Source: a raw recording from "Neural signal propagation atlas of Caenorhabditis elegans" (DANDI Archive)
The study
The authors activate single head neurons of immobilized, awake C. elegans one at a time with a cell-sized two-photon spot, about every 30 s, while imaging calcium across the head, to ask how activity propagates between neurons and how this compares with the anatomical wiring.

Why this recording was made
It is one of many from 113 wild-type-background animals, collected to cover many neuron pairs; this clip was not chosen for what it shows and may be uneventful. Worm 35, L4, strain AML462, expresses nuclear GCaMP6s (brighter = more calcium) and the light-activated actuator GUR-3/PRDX-2 throughout its neurons. Left: fluorescence; small spots are neuronal nuclei, much larger blobs probably not neurons. Right: change from the first 7 s, orange up, blue down, saturating at ±100%, averaged over two frames. Each frame is a maximum projection of about 25 planes, 2 volumes/s, 0 to 58.99 s. Pulses: SAADL, 7.5 to 8.0 s (ring at 63% from left, 55% from top of each panel, from 3 s before, red during the pulse); an unidentified neuron, 38.3 to 38.8 s, position not marked. Motion and bleaching are uncorrected; movement gives paired orange and blue edges, and a flash only during a pulse can be artefact. Scale not recorded; view may be rotated or mirrored.

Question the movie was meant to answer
Does calcium change in the targeted neuron or in any others after each pulse, and if so where, when and in which direction?

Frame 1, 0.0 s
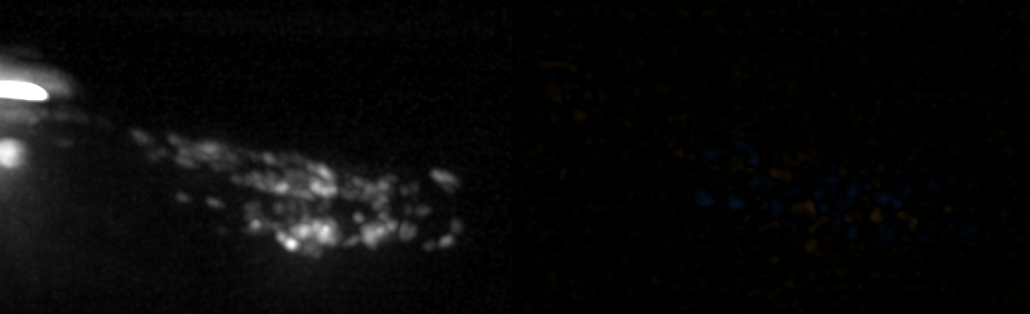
The head ganglia of an awake, immobilized L4 worm are packed around the pharynx and nerve ring, and their neuronal nuclei form two dense bands with a sparser gap between them, which is probably where the pharynx lies. The much larger, brighter bodies beyond one end of the ganglia are probably not neurons. Worm neurons mostly signal with graded potentials. Depolarization opens calcium channels, drives transmitter release, and spreads to partners through chemical synapses, gap junctions and secreted neuropeptides. Nuclear GCaMP6s reports the calcium that reaches each nucleus, a slowed and smoothed trace of that activity, and resting brightness also depends on how much sensor each cell makes.

The first pulse will use GUR-3/PRDX-2 to excite SAADL, known from other work as a cholinergic head interneuron whose process runs forward from the nerve ring and which may sense head bending. The test is whether SAADL's calcium rises, and whether other neurons then rise or fall.

For now, before any stimulation, the network sits near its own baseline. Changes are faint, patchy and of both signs, with no nucleus clearly active. They could be small spontaneous fluctuations, slight movement or noise, and they set the level an evoked response must exceed.

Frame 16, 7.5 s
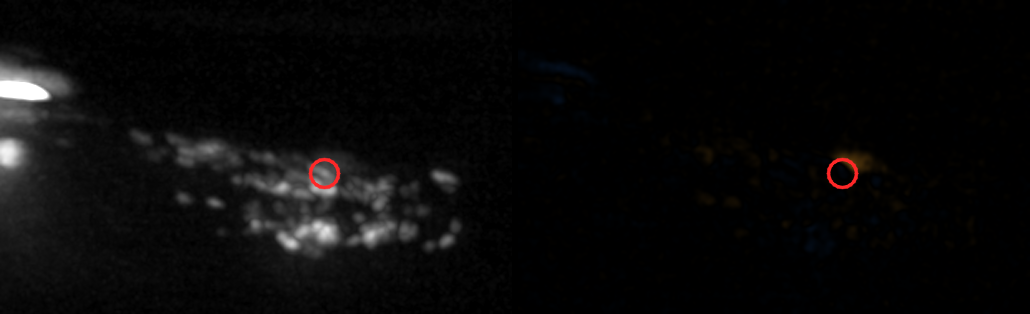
SAADL is receiving its activating light, but its nuclear calcium has not risen yet. From 1 to 6 s most of the head network stayed close to baseline. The patchy changes seen at the start were gone within a second, so they were probably slight movement or noise rather than lasting activity. The exception is a bright cluster in the opposite band: two of its nuclei begin to dim at about 4 to 7 s, one of them by some 20% before the light arrives, so a slow fall in their calcium is probably already under way.

At pulse onset, a faint, diffuse brightening appears beside SAADL, while the targeted nucleus shows no gain. Because this haze is not confined to a nucleus and coincides with the pulse, it may be stimulation light rather than calcium.

A delay would make sense. In other work, GUR-3 and PRDX-2 work together in sensing light and hydrogen peroxide (PMC9521893). The neuron must then depolarize and admit calcium, which must reach the nucleus and bind GCaMP6s. A real response should therefore outlast the pulse, ideally in SAADL's nucleus first.

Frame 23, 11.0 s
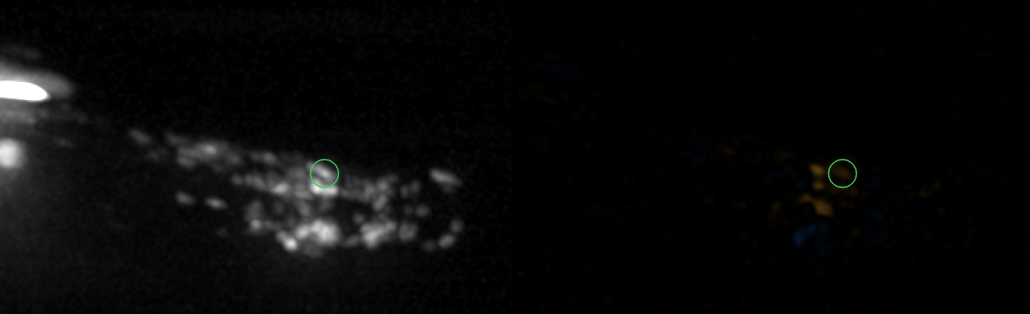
SAADL's nuclear calcium is beginning to rise, and activity now appears in its neighbours. The haze beside SAADL peaked during the pulse and was gone by 9 s, which supports reading it as light. The targeted nucleus itself, however, stays modestly raised at 8.5 to 9.5 s, after the light is off: by roughly 10 to 15% along its flank, where resting brightness was very steady, and somewhat more at its centre. It dips at 10 s, when much of the field dims briefly, probably from a small focus shift, and is raised again at 10.5 to 11 s. That is what a weak direct response should look like.

Several nuclei beside SAADL and toward the opposite band follow, faintly from about 10 s and clearly by 11 s, when some are up by half or more. They lag SAADL by roughly 1 to 2 s, a delay too long for stimulation light. Modest depolarization could release acetylcholine or pass through gap junctions, with slow nuclear reporting adding delay. Spontaneous activity could also explain the neighbours' timing.

The cluster in the opposite band keeps dimming, but because its fall began before the pulse, inhibition by SAADL is unlikely to have started it.

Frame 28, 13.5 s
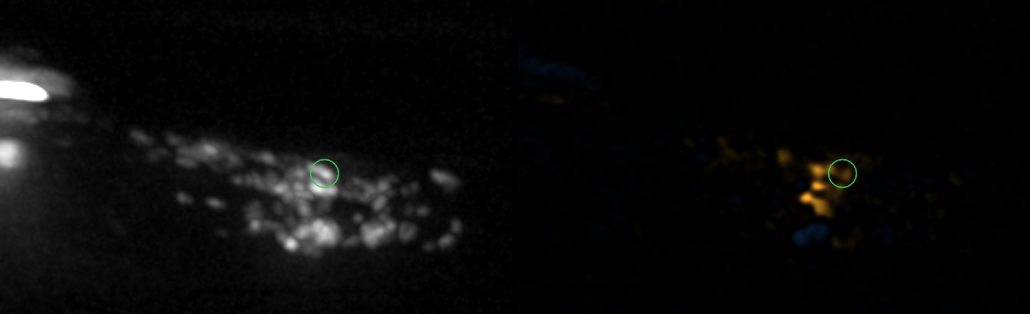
SAADL and a small group of neurons beside it are now clearly gaining calcium together. Four or so nuclei, reaching from SAADL's band toward the opposite one, brighten steadily from 11 to 13.5 s, several more than doubling, and a fainter nucleus farther along SAADL's band joins by about 12 s. Their persistence, and the near-stillness of the tissue, favour calcium over movement.

SAADL's nucleus climbs with them, to roughly 50% above its start. It gains less in proportion than its dimmer neighbours, so its change is easy to overlook, but its raised flank lies on the side away from the early neighbours, so their light cannot account for it. A rise that continues 6 s after the pulse needs a sustained drive, probably maintained depolarization, mutual excitation or slow peptide signalling, smoothed further by the nuclear sensor. SAADL's earlier start fits it triggering the group, though a spontaneous network event remains possible.

The dimmed cluster in the opposite band goes on falling at about its earlier pace, so the two changes need not be linked.

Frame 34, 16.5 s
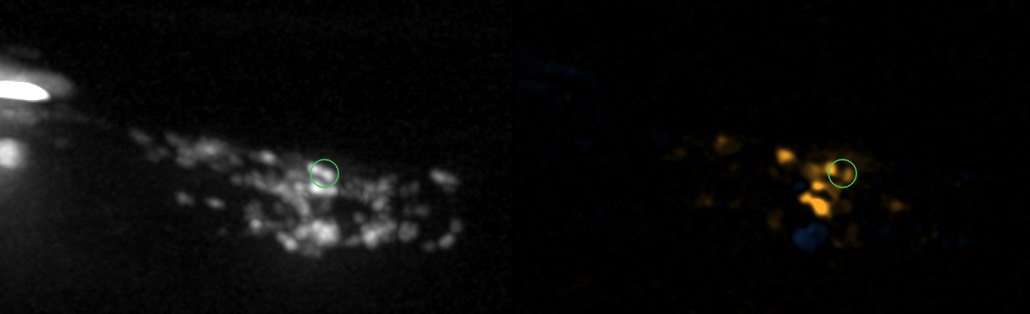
SAADL and its excited neighbours are holding high calcium while the activity becomes more widespread along SAADL's band. SAADL's nucleus now stands roughly 60 to 80% above its start, strongest toward one flank. The pair toward the opposite band strengthens until about 14.5 s and then stays near the top of the display, so further growth there could be hidden. The nucleus farther along SAADL's band keeps climbing, and a weaker one beyond it emerges at about 14 to 15 s. This staggered recruitment over seconds fits graded depolarization being maintained by recurrent synapses, gap junctions or peptides, though which applies is a guess.

One early riser beside SAADL passes its peak near 13.5 s while a spot at the edge of the target site more than doubles. The tissue has shifted by much less than a nucleus, so these are two neurons with different time courses, not one displaced nucleus.

The dimmed cluster keeps falling and its brightest nucleus, steady until recently, now joins. A nucleus in SAADL's own band, next to the excited ones, is also down by about a fifth, a loss that developed mostly after the pulse. Reciprocal inhibition is possible for these later falls, but the cluster's early start still argues against SAADL as its initial cause.

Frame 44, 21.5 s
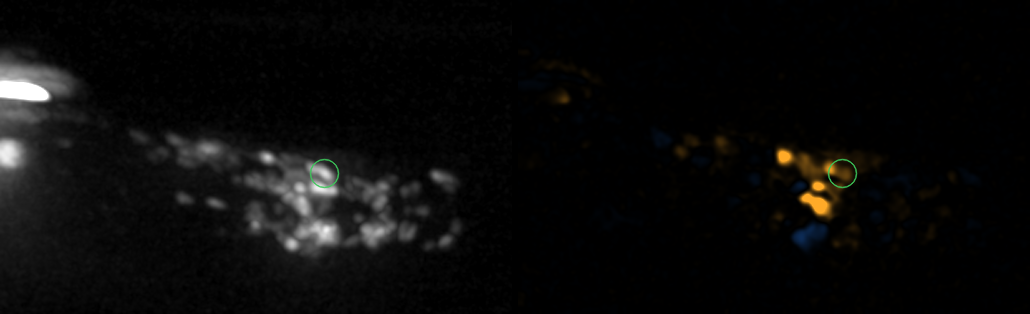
The excited group has settled into a sustained high-calcium state, now 14 s after a half-second pulse, while SAADL itself has begun to ease. SAADL's nucleus peaked at about 17 to 19 s and is slipping back, still more than half above its start. The pair toward the opposite band stays near the display ceiling, and the nucleus farther along SAADL's band climbs to about three times its resting brightness by 20 s. The weaker nucleus beyond it has nearly doubled. Between SAADL and that nucleus, a dim neighbour starts to brighten from about 17 s, so recruitment is still going on.

GCaMP6s decay alone would not produce such late rises, so some neurons are probably still depolarized. In other work, RMD head motor neurons can hold plateau potentials (PMC6602206), and head networks can switch between states lasting many seconds. SAADL's fall while its neighbours stay high suggests that the state no longer depends on SAADL, whether SAADL triggered it or it arose spontaneously.

The dimmed cluster deepens further, its nuclei now roughly 30 to 50% below their start. That fits opposing activity, but the steady course since before the pulse, bleaching or a shift in depth could contribute.

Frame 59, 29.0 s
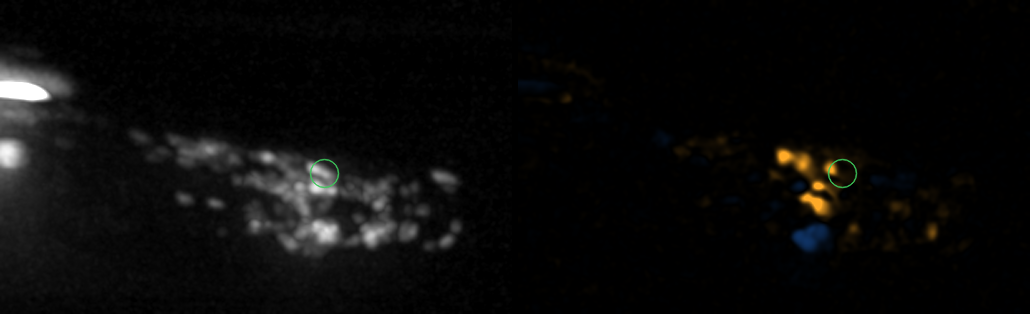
The excited group is holding its high-calcium state past 21 s after the pulse, but its membership is shifting. The pair toward the opposite band passes its peak and loses a little by 29 s, which suggests its drive is beginning to ease, and the weak nucleus far along SAADL's band has lost half of its gain. Meanwhile the late recruit between SAADL and the earlier riser along its band goes on strengthening, separating from the diffuse gain around it by 25 s and reaching more than twice its resting brightness by 29 s. Unequal timing suggests that each neuron integrates shared drive at its own pace, rather than all of them decaying from one brief input.

SAADL has lost more than half of its gain by 29 s while the spot at its edge persists at about double its start. Their different time courses make that spot a neighbour rather than SAADL itself, and show that SAADL repolarizes before the group it may have set off.

The dimmed cluster slowly deepens. A comparably bright nucleus in the same band does not dim, which argues against uniform bleaching and favours falling calcium, perhaps through inhibition, though a change in depth remains possible. A few gains toward the far end of the opposite band, faint since about 20 s, become clearer; the strongest nucleus is now up by about half.

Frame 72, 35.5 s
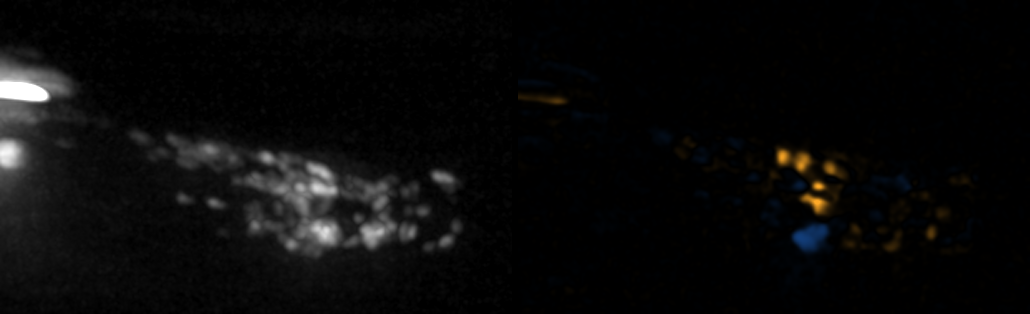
The excited group is easing from its high-calcium state, slowly and unequally. The pair toward the opposite band has lost about a third of its gain since 29 s, although the display ceiling hides much of the fall, and the two nuclei farther along SAADL's band lose rather less. All are still well above baseline 28 s after the pulse, so this is probably gradual repolarization or weakening shared drive rather than an abrupt switch back. A bright nucleus in the opposite band is still at its starting level, so bleaching adds little.

SAADL is nearly back at its resting level, while the spot at the edge of its site, though weaker, is still clearly raised. The spot's spread partway into the site at 35.5 s does not change this, since the two have followed different courses throughout.

The dimmed cluster goes on deepening, to between half and three quarters below its start, while the excited group eases. Strict reciprocal inhibition would predict some recovery, although a slow sensor could mask it. The gains near the far end of the opposite band persist, leaving the network partly elevated before the second pulse.

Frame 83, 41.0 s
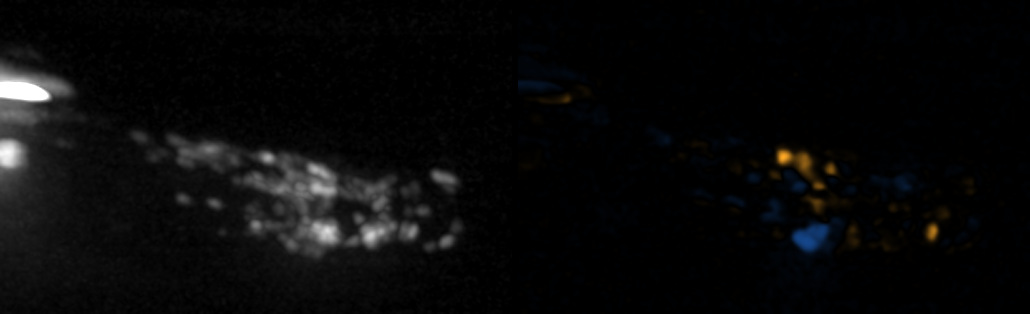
The early excited group is losing its high-calcium state, and the second pulse has not clearly recruited a new set of neurons. The pair toward the opposite band, already easing for some 10 s, has lost most of its gain by 41 s and falls through the 38.3 s pulse without a distinct break. Its decline therefore probably reflects fading drive rather than inhibition by the new target; frame-to-frame flicker from small focus shifts exaggerates single steps such as the one at 41 s. The nuclei farther along SAADL's band keep more of their gain, so the group is not switching off together. SAADL itself is back near its resting level.

One nucleus near the far end of the opposite band strengthens to about twice its resting brightness by 41 s. Its rise has been building for some 20 s and was already strong at 37 s, so the pulse could at most have added to it.

The dimmed cluster is levelling off at its low value despite the fading pair, which further weakens strict reciprocal inhibition. No flash of stimulation light marks the second target, so its own response cannot be checked. At 2 to 3 s, a slow response elsewhere could still be developing.

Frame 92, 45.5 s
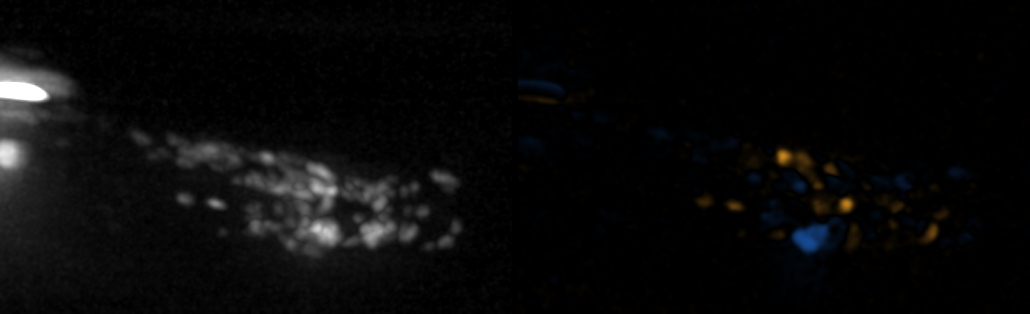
A new neuron is gaining calcium while the early excited group keeps easing. It lies in the sparser zone between SAADL and the opposite band, beside the early pair but well clear of it. It reads slightly higher from about the time of the second pulse, then steps up at about 42.5 to 43 s to roughly one and a half to two times its resting brightness. The tissue has moved by less than a tenth of the distance to the pair, so this is a separate cell. A start 4 to 5 s after the second pulse would fit slow propagation from the unidentified target, but one dim nucleus and one pulse cannot exclude spontaneous activity.

The pair itself continues to fade, both members together, toward baseline. That fits a shared drive running down.

Two isolated nuclei in the gap toward the large bodies, perhaps pharyngeal neurons, look brighter at 43 and 45.5 s, but they flicker in step with each other and by nearly as much before the pulse, so small focus shifts probably explain them. The same flicker exaggerates the new neuron's peaks, though not its lasting step.

The nuclei along SAADL's band remain raised but slightly weaker, and the dimmed cluster stays at its low level. The far-end nucleus is still raised, with some flicker.

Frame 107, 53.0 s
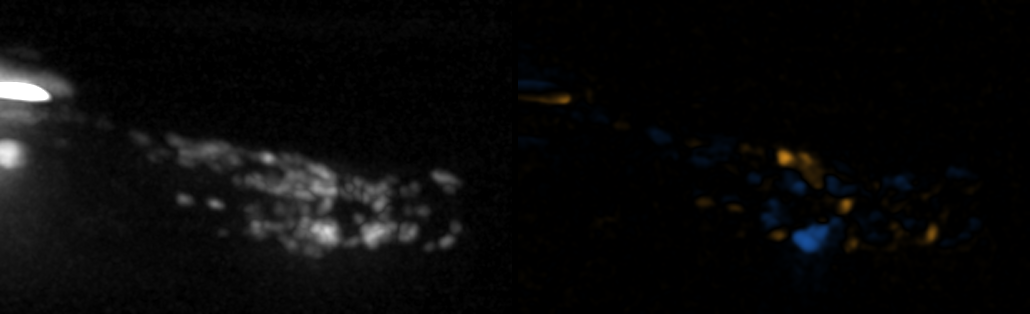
The network is relaxing unevenly, but the neuron that brightened after the second pulse keeps its calcium. Between SAADL and the opposite band, it settles from its 43 to 45.5 s peaks to about 60% above its start and holds there to 53 s. Since it stays raised some 10 s after it stepped up, a brief flash or a passing shift in focus is an unlikely cause, and continued depolarization is likelier. The two isolated nuclei in the gap show no lasting gain.

The early pair has faded into the background by about 51 s. The nuclei along SAADL's band fluctuate without a clear trend and are still about twice their resting brightness 45 s after SAADL's pulse, which probably means continuing depolarization in those cells rather than slow sensor decay.

The spot at the edge of SAADL's site has faded almost to baseline, and SAADL stays at rest. Bright nuclei next to SAADL now sit about a fifth below their starting level; bleaching or focus may explain part of that, as a bright nucleus in the opposite band has lost about a tenth. The far-end nucleus flickers but stays raised. The dimmed cluster is unchanged.

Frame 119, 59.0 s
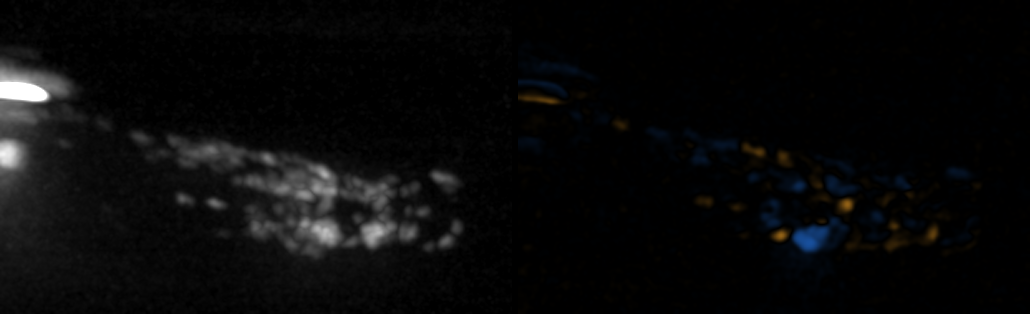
The neurons along SAADL's band are drifting back toward baseline, while the neuron that rose after the second pulse still holds raised calcium 20 s after that pulse. The band's gain rises and falls from frame to frame, as small focus shifts would produce, but its average drops by a third or more between 53 and 59 s, which suggests slow repolarization, with bleaching possibly adding a little. The new neuron dips at 54 s along with the general flicker and then averages about 70 to 90% above its start, probably through persistent drive. The early pair is fully back at baseline. The far-end nucleus fades after about 54 s, and the dimmed cluster is unchanged.

Overall, SAADL's nucleus rose weakly just after its pulse, reached about 70% above its start 10 s later, and was back near rest before the second pulse. Neighbours brightened about 2 to 3 s after the pulse and outlasted it by tens of seconds. The second pulse was followed by one lasting rise, in a single dim neuron. With one pulse per target, evoked propagation cannot be separated from spontaneous activity.

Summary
Head neurons in *C. elegans* signal largely through graded potentials, exchanged via synapses, gap junctions and peptides; nuclear GCaMP6s reports the resulting calcium late and smoothed. Before SAADL's pulse at 7.5 s activity stayed near baseline, except that a cluster in the opposite band had begun to dim from about 4 s. A diffuse haze during the pulse, probably stimulation light, was gone by 9 s. SAADL's nucleus stayed slightly raised at 8.5 to 9.5 s, climbed to about 70% above its start by 17 to 19 s, lost half of that by 25 s and was near rest by 38 s. Neighbouring nuclei brightened from about 10 s, several to two or three times their resting level, and others along SAADL's band joined until about 29 s. This staggered rise outlasted SAADL's own, so it was probably maintained by recurrent or peptide signalling or by a spontaneous network state. The pair toward the opposite band eased from about 26 s, before the second pulse at 38.3 s, and was at baseline by about 51 s. From about 43 s a separate, dim neuron beside that pair stepped up and stayed raised to the end. The opposite-band cluster fell to between 60 and 75% below its start and levelled off at about 40 s.

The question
The movie answers partly. After SAADL's pulse, calcium very probably rose in SAADL itself: weakly by 8.5 to 9.5 s, by 60 to 80% at 15 to 19 s, and back near rest before the second pulse. It also rose in several neighbours: weakly from 10 s, clearly at 11 to 13.5 s, and still at 29 s. These gains outlast the pulse, and the tissue moved by far less than a nucleus, so they are neither a light flash nor displacement. The order, SAADL first and neighbours 1 to 2 s later, fits propagation. Calcium appears to fall in the opposite-band cluster, where two nuclei began too early to credit to SAADL, and in one nucleus of SAADL's band, mostly after the pulse. After the second pulse, one neuron between SAADL and the opposite band rose by 50% or more from about 43 s and held; the far-end nucleus bright at 41 s was already rising beforehand. Flicker of two gap nuclei is probably focus. A single pulse per target cannot establish causation.

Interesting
1. SAADL's response was modest and its neighbours' larger and longer. Dim resting nuclei give larger relative changes, so this need not mean stronger activity, but SAADL returned to rest while they stayed high. Confidence is high in both rises and low in SAADL causing the second. Overlap of cells in the depth projection could still mix signals at its site. Repeated pulses, sham pulses and off-target pulses, with SAADL's membrane voltage recorded, would separate these.

2. The excited group held calcium for over 20 s, with late recruits. This could be a plateau or a slow peptide-driven state. I am fairly sure of the persistence, unsure of the mechanism. Repeating in *unc-31* mutants, which are deficient in dense-core vesicle release, and in gap-junction mutants would test it.

3. One of the brightest opposite-band nuclei, with its cluster, dims to a new low while a comparably bright nucleus nearby stays bright to about 38 s. Two members began before the pulse and the brightest only several seconds after it. That could be a falling tonic state. Confidence is moderate, because a change in depth or uneven bleaching remains possible. A calcium-insensitive reference fluorophore, three-dimensional tracking and unstimulated recordings would decide.

4. The neuron that rose 4 to 5 s after the second pulse is the only candidate response to it. Confidence is moderate in the rise and low in its cause; knowing the target and repeating the pulse would test it.

